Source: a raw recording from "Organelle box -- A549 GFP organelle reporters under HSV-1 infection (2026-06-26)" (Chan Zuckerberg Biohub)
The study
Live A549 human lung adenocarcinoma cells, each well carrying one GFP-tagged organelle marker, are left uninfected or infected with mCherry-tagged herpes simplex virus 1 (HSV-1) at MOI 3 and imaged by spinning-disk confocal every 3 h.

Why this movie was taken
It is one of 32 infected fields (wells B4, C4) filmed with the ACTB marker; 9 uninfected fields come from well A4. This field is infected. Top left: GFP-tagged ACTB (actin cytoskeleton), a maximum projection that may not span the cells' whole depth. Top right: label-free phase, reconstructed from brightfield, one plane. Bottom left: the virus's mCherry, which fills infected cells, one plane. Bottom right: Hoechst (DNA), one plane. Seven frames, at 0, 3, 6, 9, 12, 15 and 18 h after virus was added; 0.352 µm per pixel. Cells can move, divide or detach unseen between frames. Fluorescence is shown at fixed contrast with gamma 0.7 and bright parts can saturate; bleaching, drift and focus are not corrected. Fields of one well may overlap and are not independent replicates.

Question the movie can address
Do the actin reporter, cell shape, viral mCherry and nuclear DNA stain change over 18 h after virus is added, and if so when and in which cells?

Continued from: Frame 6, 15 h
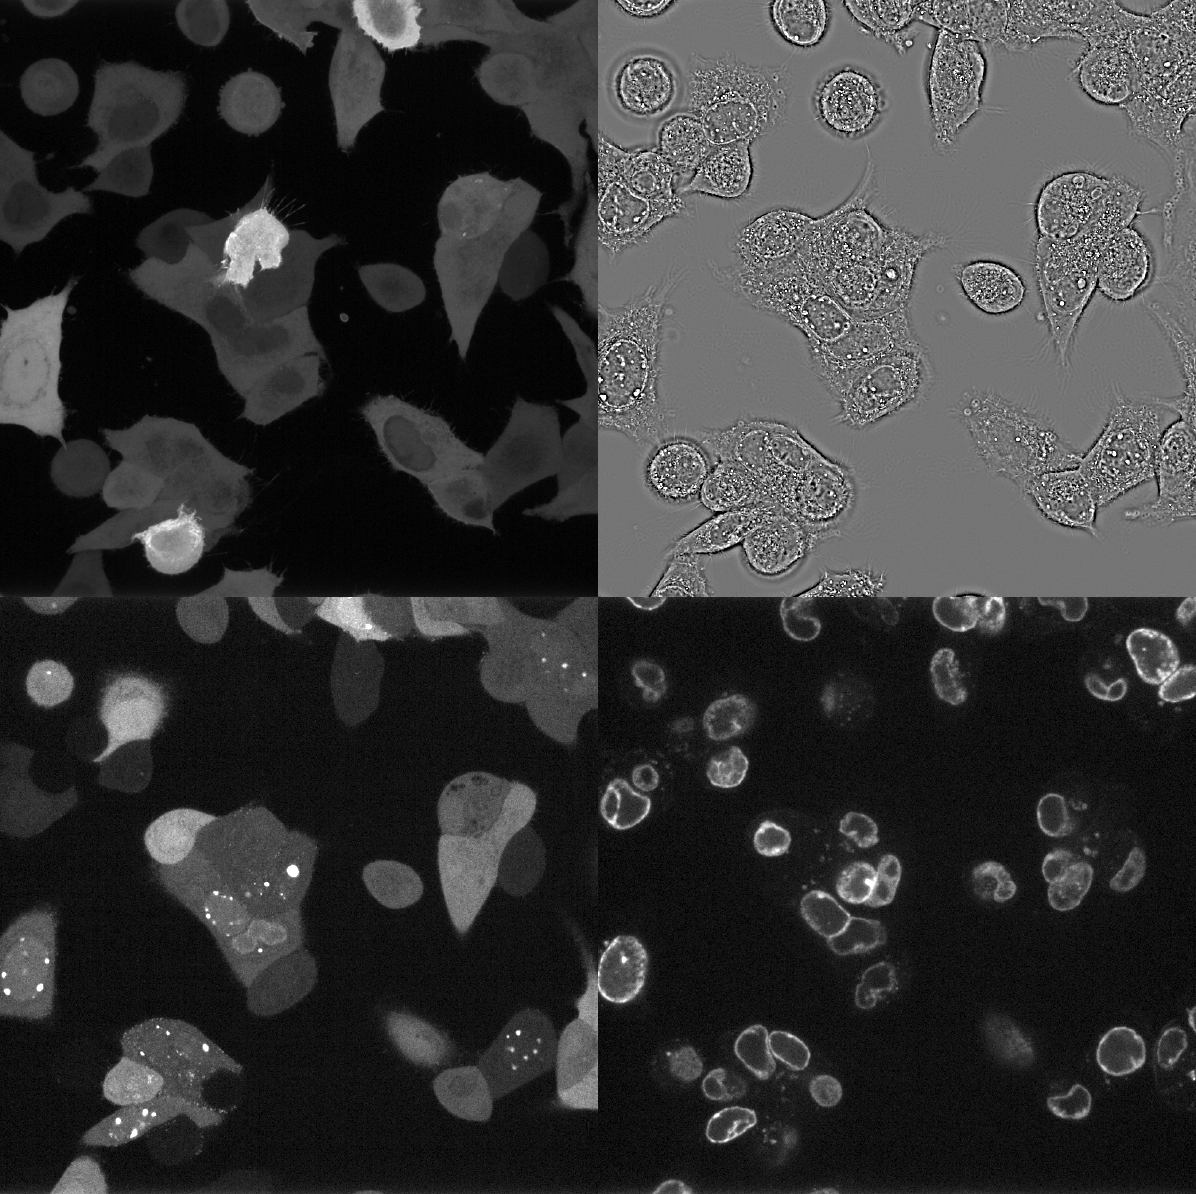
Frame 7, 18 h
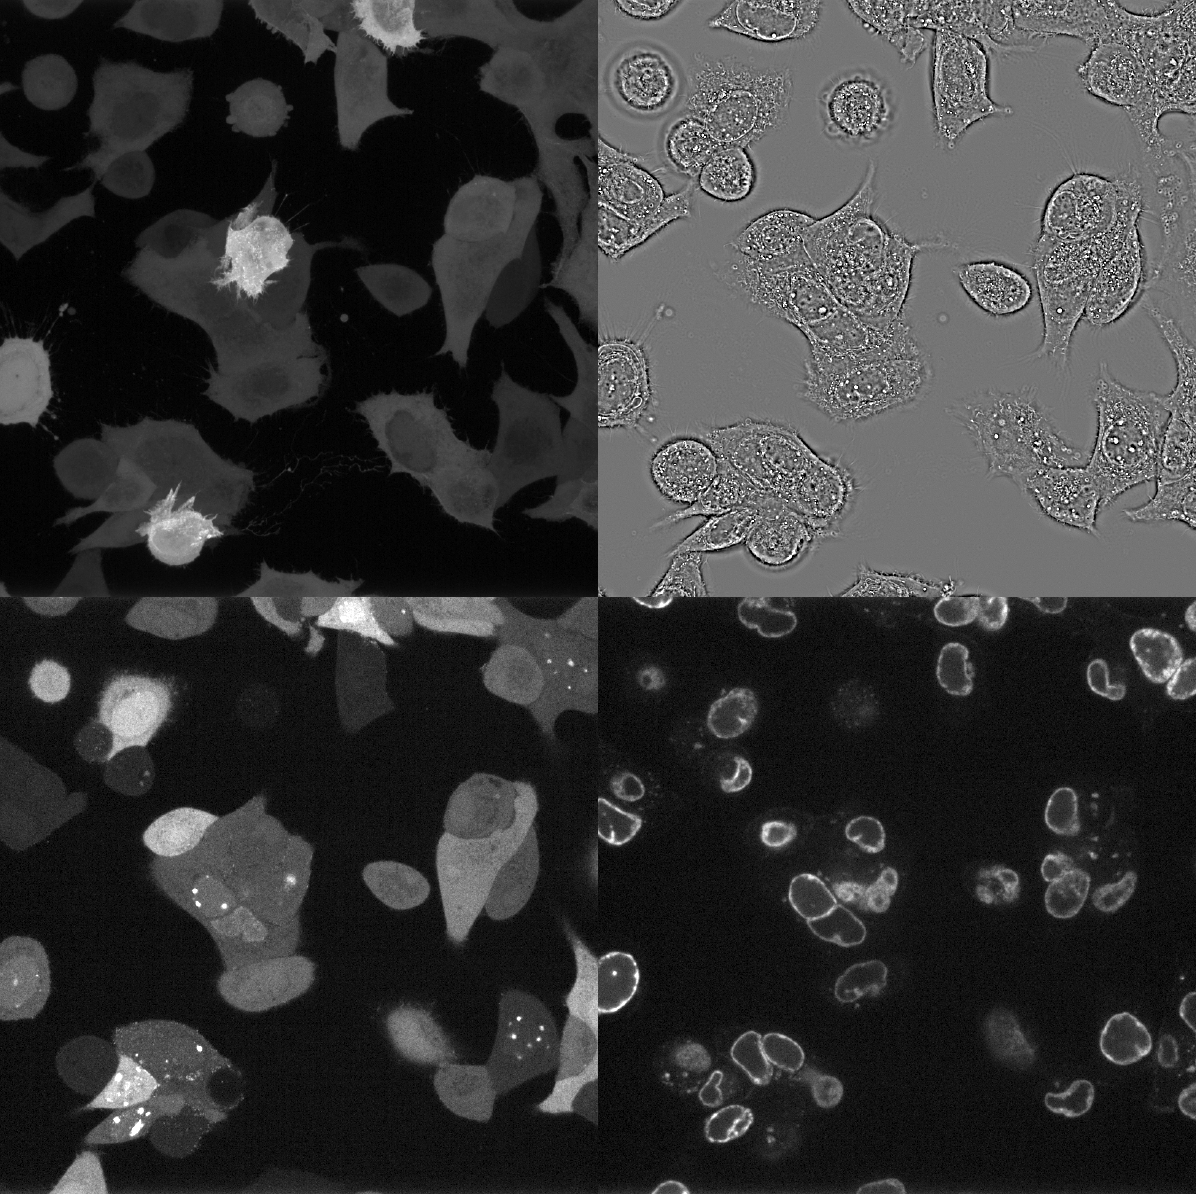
Infection continues to spread through the viral programme without widespread cell loss. mCherry rises in late cells such as the lowest one in the central patch, which also flattens, and in the round lower bright GFP-ACTB cell, and it now appears very faintly in the blebbing round cell above the centre. The lower-right nucleus keeps its puncta within a Hoechst rim, consistent with stable viral sites. Puncta in the central and left-edge cells are fewer, through dispersal or movement out of the plane.

The upper and lower parts of the central patch, unequal in mCherry since 9 h, now match. Their cytoplasms have probably joined, although the bright GFP-ACTB cell lying over the patch has not shared its label. The lowest cell remains distinct.

Actin remodelling remains active late. The left-edge cell contracts sharply, leaving radial, beaded retraction fibres, while the lower bright GFP-ACTB cell grows new spikes. The wavy threads between the lower patches persist along the course they held at 12 h, which favours durable retraction fibres anchored to the substrate. Related alphaherpesviruses can induce long membrane projections through the US3 kinase (PMC13431605), so a viral contribution is not excluded.

The vacuoles have largely vanished from the cell by the upper-right wedge, so they were probably transient or have left the plane.

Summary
HSV-1 delivers its DNA to the nucleus and expresses its genes there, while the host's actin cortex and adhesions set cell shape. At 0 h, A549 cells formed a mostly flat patch with largely diffuse GFP-ACTB and no detectable viral mCherry. By 3 h, some had contracted; by 6 h, the patch had opened and many were round, spiky or blebbing, although only a few showed faint mCherry. By 9 h, mCherry was widespread and many nuclei had Hoechst rims around dim interiors, probably because viral replication compartments displaced host chromatin (PMC6832731). GFP-ACTB also became less excluded from nuclei. From 9 to 18 h, mCherry rose and formed puncta mainly inside nuclei, several round cells spread again, and some neighbours probably fused. Bright GFP-ACTB cells contracted, leaving retraction fibres from 9 h that persisted as wavy threads. Some round cells persisted, but there was no widespread cell loss. Early contraction was therefore partly reversible and did not simply track viral expression.

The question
Yes, with limits. Cell shape changes first: cells cover 73% of the field at 3 h, 45% at 6 h and 40% at 9 h, and partly respread from 12 h. mCherry appears at 6 h in a few cells, is widespread by 9 h and rises through 18 h, with uneven timing. Hoechst rims appear in a few nuclei at 6 h and about half by 9 h, then persist, including in flat cells. Typical nuclear GFP-ACTB rises from about 0.6 of the cytoplasm to near-equal by 9 h, less in flat cells; projection through thick cells prevents firm proof of nuclear entry. Three uninfected fields instead spread towards confluence and divide, with no widespread rounding or Hoechst rims and a steady nuclear ratio near 0.6; two other infected fields match this one. The changes therefore go with the infected wells, but all controls come from one well, and cause cannot be assigned to each cell because mCherry lags entry.

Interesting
1. Chromatin may reorganise before mCherry is detectable. At 9 h the lower-right cell's nucleus had a dim centre but background mCherry; by 12 h mCherry appeared, with a punctum in that dim region. Moderate confidence; test with ICP8 staining and a replication inhibitor.

2. Neighbouring cells probably fuse. Two central cells, separate at 6 h, shared even GFP-ACTB and mCherry at 9 h; a positive and a negative cell became one binucleate wedge by 12 h; the parts of the central patch evened out by 18 h. Moderate confidence: overlap or independent expression could mimic mixing, uninfected A549 cells can be multinucleate, and one bright GFP-ACTB cell did not share its label. Test by mixing differently labelled cells, with membrane staining and z-stacks.

3. Wavy GFP-ACTB threads span ground the lower bright cell had vacated, from 9–12 h to 18 h. They are probably long-lived retraction fibres; a virus-induced contribution is possible. Moderate confidence; test with minute-scale imaging and comparison with uninfected cells that retract. Labelled capsids would show whether the threads carry virus.

